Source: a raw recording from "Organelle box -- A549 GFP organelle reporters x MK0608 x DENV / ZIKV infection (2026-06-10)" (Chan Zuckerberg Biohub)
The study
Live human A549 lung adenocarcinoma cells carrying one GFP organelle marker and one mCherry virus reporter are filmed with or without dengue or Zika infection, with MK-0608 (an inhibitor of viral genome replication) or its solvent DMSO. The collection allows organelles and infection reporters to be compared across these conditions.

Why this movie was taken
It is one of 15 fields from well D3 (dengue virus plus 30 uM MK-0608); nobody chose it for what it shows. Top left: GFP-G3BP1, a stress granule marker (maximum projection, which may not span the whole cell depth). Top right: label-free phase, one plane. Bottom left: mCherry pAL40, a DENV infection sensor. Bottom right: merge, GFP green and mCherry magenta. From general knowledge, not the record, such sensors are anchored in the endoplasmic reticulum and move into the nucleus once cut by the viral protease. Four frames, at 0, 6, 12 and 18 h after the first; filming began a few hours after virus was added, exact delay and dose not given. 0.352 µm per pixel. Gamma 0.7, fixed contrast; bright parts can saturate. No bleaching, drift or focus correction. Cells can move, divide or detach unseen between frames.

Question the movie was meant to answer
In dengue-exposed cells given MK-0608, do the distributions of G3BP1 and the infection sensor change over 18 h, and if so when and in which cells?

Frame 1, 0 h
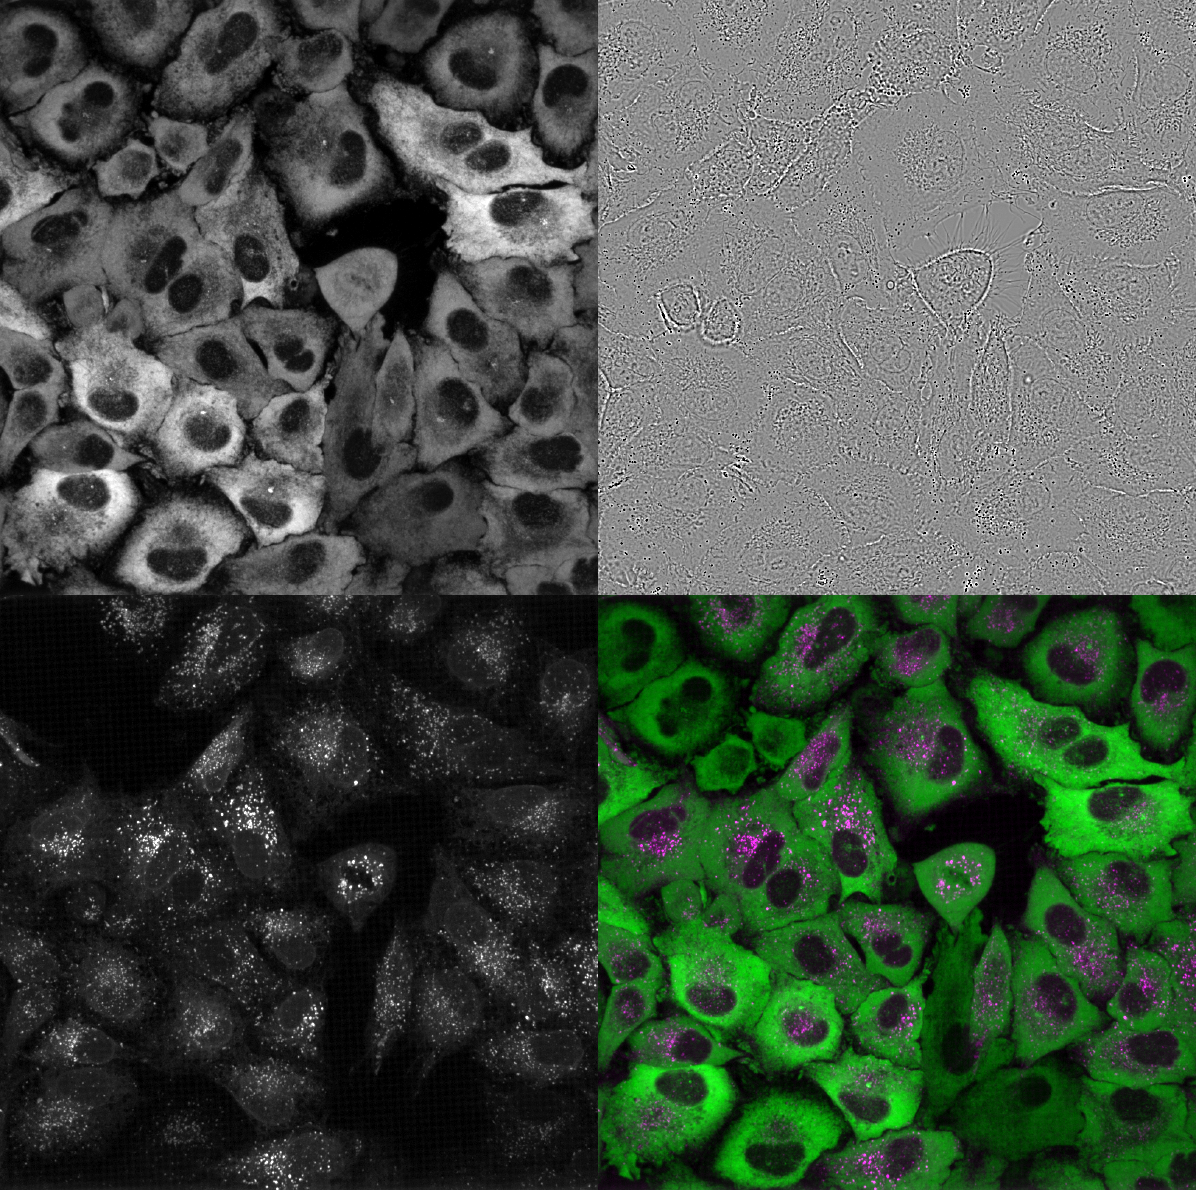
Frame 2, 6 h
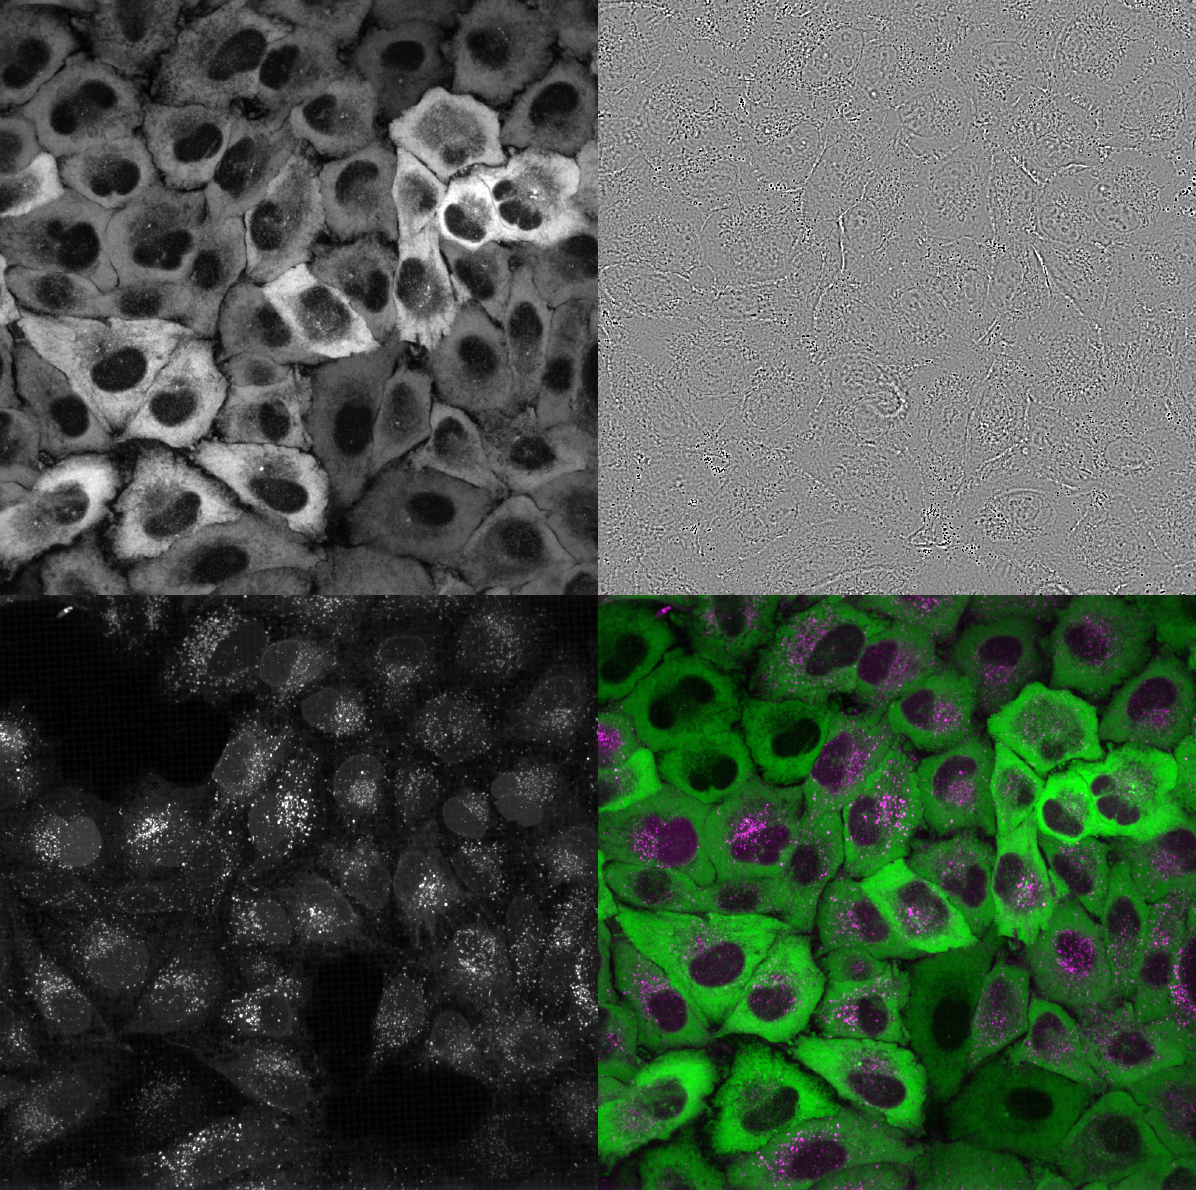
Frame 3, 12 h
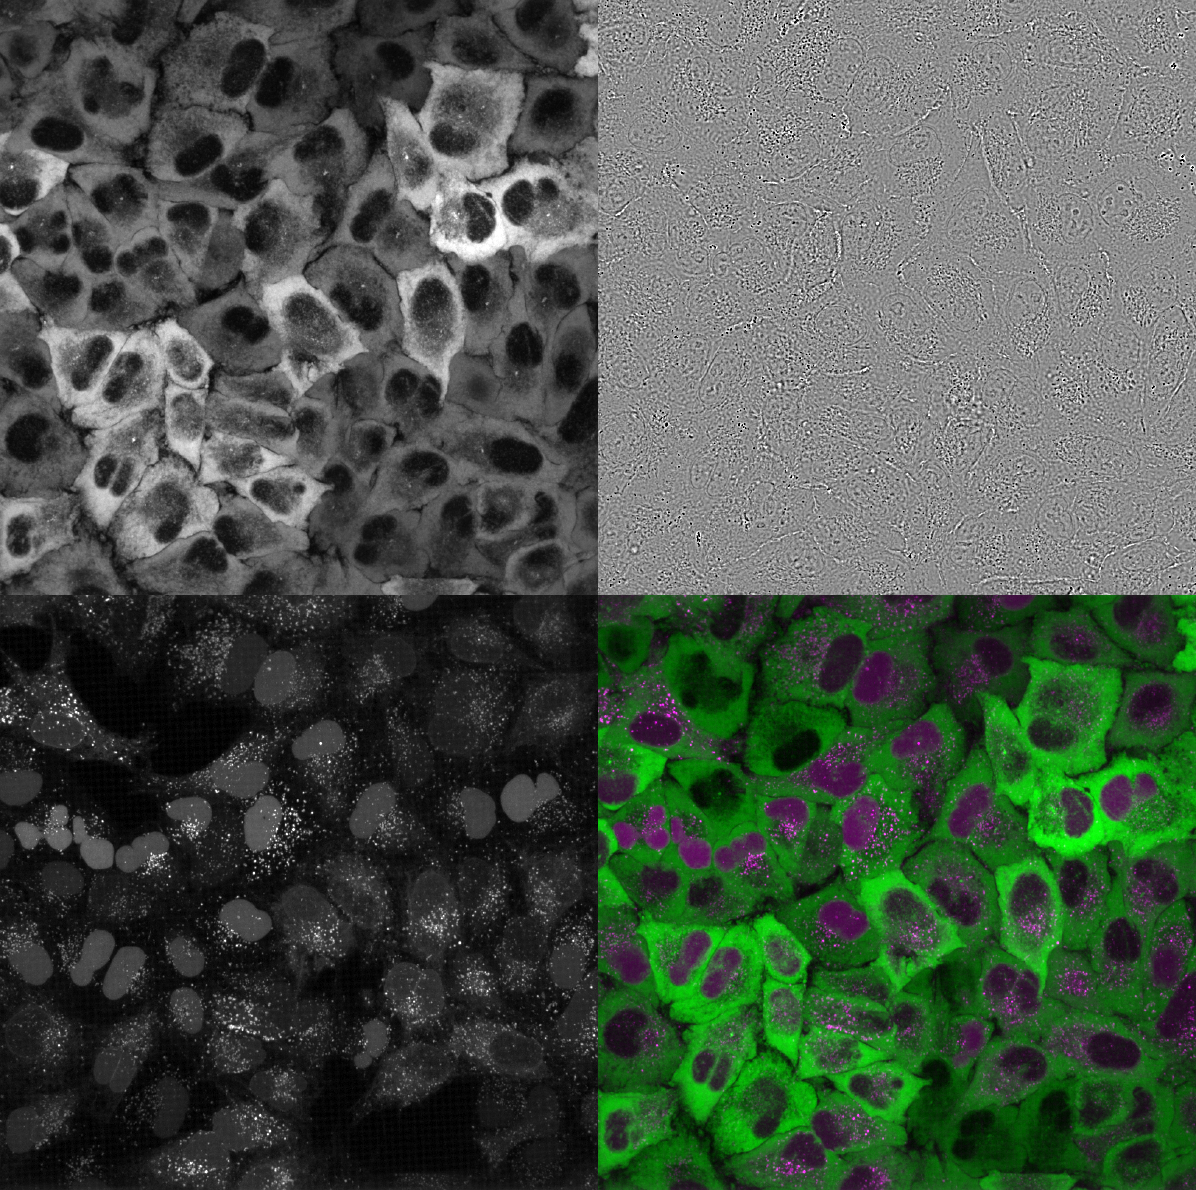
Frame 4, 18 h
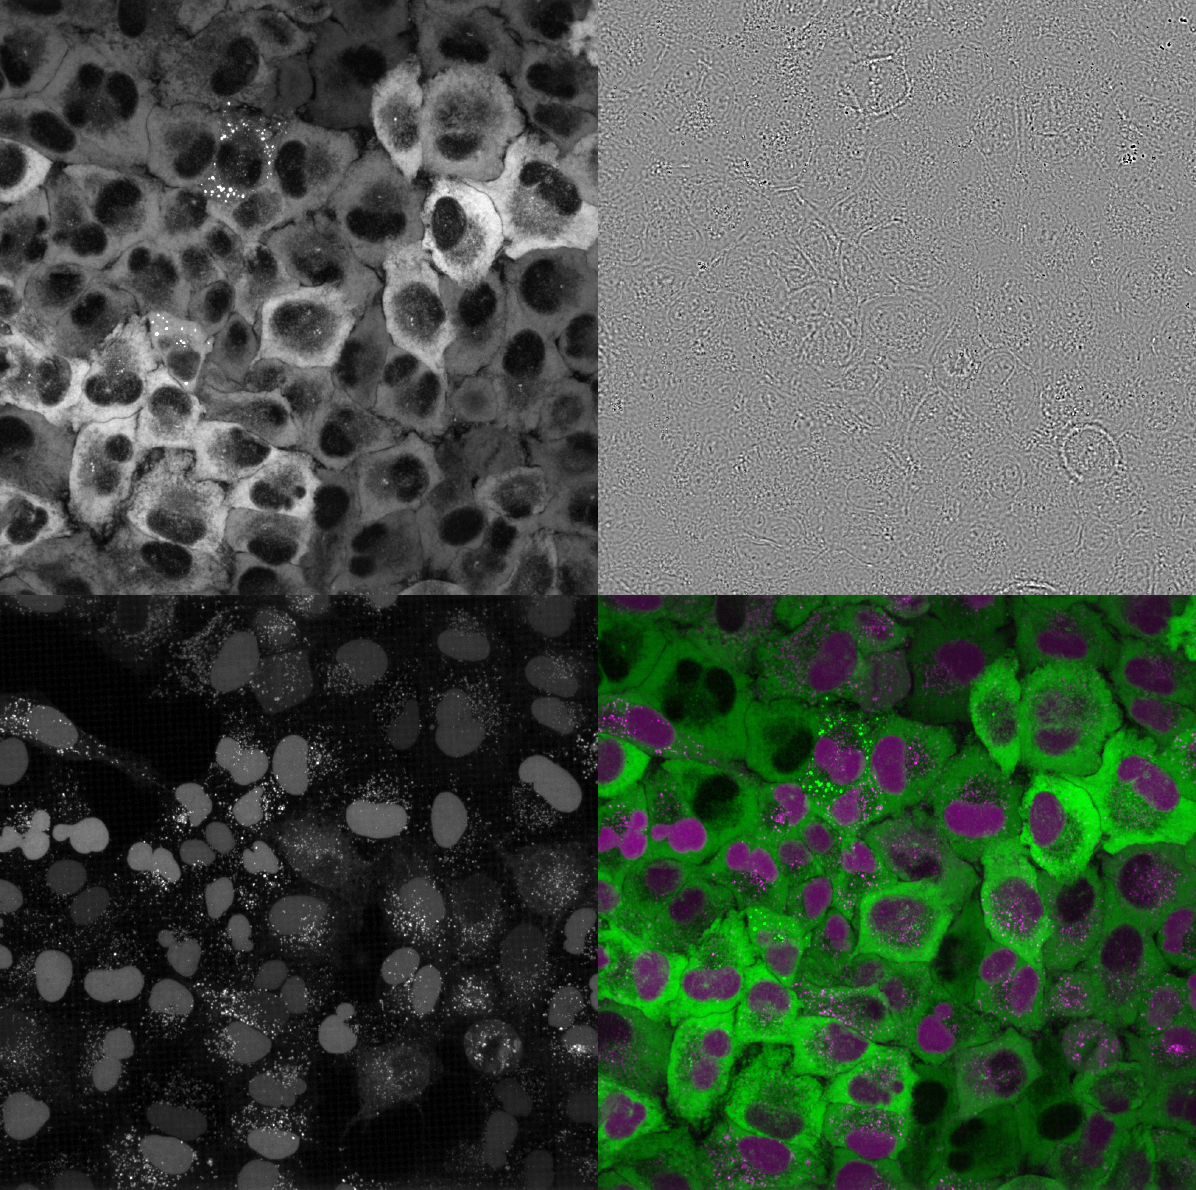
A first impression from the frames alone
Sensor cleavage continues to spread to nearly all scorable cells under MK-0608, as a delay and not a block. Frames: filled nuclei rise from few at 6 h to about half at 12 h and about nine in ten at 18 h, while uninfected fields with or without drug stay near zero. Knowledge: incoming genomes can be translated without replication, and nuclear mCherry is a cumulative readout. Inference: low protease acting steadily on a reporter that integrates over time could give this late, near-complete conversion without any copying; leaky replication is the alternative. The reporter alone cannot separate them.

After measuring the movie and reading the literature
Dengue protease signal arrives late under MK-0608
In two fields of one well of dengue-exposed human lung cells given 30 µM of a drug meant to stop the virus copying itself, the sensor for the viral protease had still switched on in 90 of 122 scored nuclei by the last frame, about six to seven hours later than in one well without the drug; whether the virus was still copying itself was not measured.

The infection sensor sits on the ER until dengue protease cuts it, then fills the nucleus. In this MK-0608-treated, dengue-exposed field almost no nuclei were filled at 0 or 6 h, many at 12 h and most at 18 h. With a nucleus-to-ring ratio above 3 as filled, the fractions were 0.03, 0.05, 0.42 and 0.78 (50/64). A looser cut gives the first reader's 'half' and 'nine in ten' (0.54, 0.86), but also marks up to a fifth of uninfected nuclei. A second field of the same well repeats it (0, 0.04, 0.40, 0.69). Together, 90/122 nuclei were filled at 18 h, against 0/84 in two uninfected fields. The drug alone did not release the sensor. 'Nearly all' is too strong; three quarters is nearer. The right third of the field was the weakest, not among the strongest.

Solvent-treated infected fields filled sooner: 31/75 at 6 h and 87/94 at 12 h, against 4/85 and 40/98 with drug. Half-filling came near 7.0 h without and 13.7 h with drug. Drug at 12 h could not be told from solvent at 6 h (p=0.31), but drug at 18 h still lagged solvent at 12 h (median ratio 6.6 v 12.7). So the sensor is delayed and not blocked over this window. Each arm is one well, so lower virus input in D3 could look the same; cause is untested.

Why the sensor converts is also untested: no RNA was measured and no replication-dead genome was used. I favour slowed but continuing replication over translation of incoming genomes alone. Drug fields matched mock at 6 h, then rose steeply and lost the ER pool. A constant-protease model fits poorly. Linear accumulation is not excluded, and the model prefers linear growth even in solvent wells, so it discriminates little. A few cells with coarse G3BP1 granules appear at 18 h in both drug fields and earlier in solvent fields. These often follow viral double-stranded RNA, but they were scored by eye, only one uninfected field was viewed for them, and an automated count failed to separate the conditions.

In print, MK-0608 is active on dengue in A549; a protease-to-nucleus sensor readout already falls dose-dependently with its parent analogue; ER-anchored sensors convert from about 8 h in dengue; weakened polymerases give lagging replicons. Left as new is only the per-cell course under this drug. It is a caution that a late yes-or-no sensor readout can hide drug action, and otherwise ordinary.

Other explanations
1. Translation of incoming genomes only, read by an integrating reporter (first reader's preferred route): about 0.17. For: the reporter is cumulative; linear accumulation is not excluded (0.18) and is even preferred for DMSO. Against: no excess over mock at 6 h, then 40/98 and 90/122 filled with ER-pool loss; incoming RNA is expected to decay (general knowledge); granule cells. Needed test: replication-dead genome; cannot be run here. 
2. Lower effective virus dose or later infection in well D3 than C3, drug nearly inert: about 0.15. For: one well per arm; lower input also gives a later rise. Against: MK-0608 inhibits DENV2 in A549 in print. Needed test: replicate wells; not available. 
3. Secondary spread from early cells: about 0.05. For: left-to-right gradient in the main field. Against: filling in all thirds within one interval; it needs replication anyway. 
4. Drug-induced sensor leakage: about 0.02. Against: uninfected MK-0608 field has no nucleus above 3 at any of four times. 
5. Display, bleaching, focus, projection or segmentation artefact: about 0.01. Against: plain to the eye, ratio-based, mock flat.

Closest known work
Nearest: PMC5697845 (opened in passages). Dengue protease sensor releasing a nuclear Cre; 2'-C-methyladenosine, the parent analogue of MK-0608, given after a 3 h infection at MOI 5, dose-dependently lowered the sensor readout of 24 h virus titre. Same: protease-to-nucleus sensor, drug class. Different: endpoint population readout of titre, not MK-0608, no time course or single cells. 
PMC9640912 (opened in passages): ER-anchored NLS reporter; DENV signal from about 8 h after infection, rising to the end. Same: sensor principle. Different: U2OS/Huh7; no polymerase inhibitor in the passages returned. 
PMC12928577 (opened in passages): MK-0608 inhibits DENV2 in A549 (E antigen, 24 h). Same: drug, cell, virus. Different: fixed endpoint, no protease timing. 
PMC4862633 (opened in passages): same compound on Zika in Vero; potency kept if added up to about 10 h after infection. This speaks against late addition alone as the cause, if dengue in A549 behaves alike. 
PMC4976923 (opened in passages): replicons with weakened polymerase lag, then narrow the gap. Same: delay. Different: mutants, luciferase, BHK-21. 
PMC7307175 (abstract only): PKR-mediated antiviral stress granules. 
Left as new: only the hourly-scale, per-cell course of protease-sensor conversion under MK-0608; not found in checks.

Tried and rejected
A check gave no output. First segmentation counted cell-free gaps and sensor-dark areas as nuclei; tightened in a check. Ratio >2 rejected as main cut because it scores up to 19% of uninfected nuclei. Automated G3BP1 clusters rejected as non-specific. Pool model kept only as weak evidence: no single form wins in both arms. Single-cell tracking over 6 h gaps not attempted. Unopened: D3_5, D3_2, 06_000001, 07_001000 (limit of five).

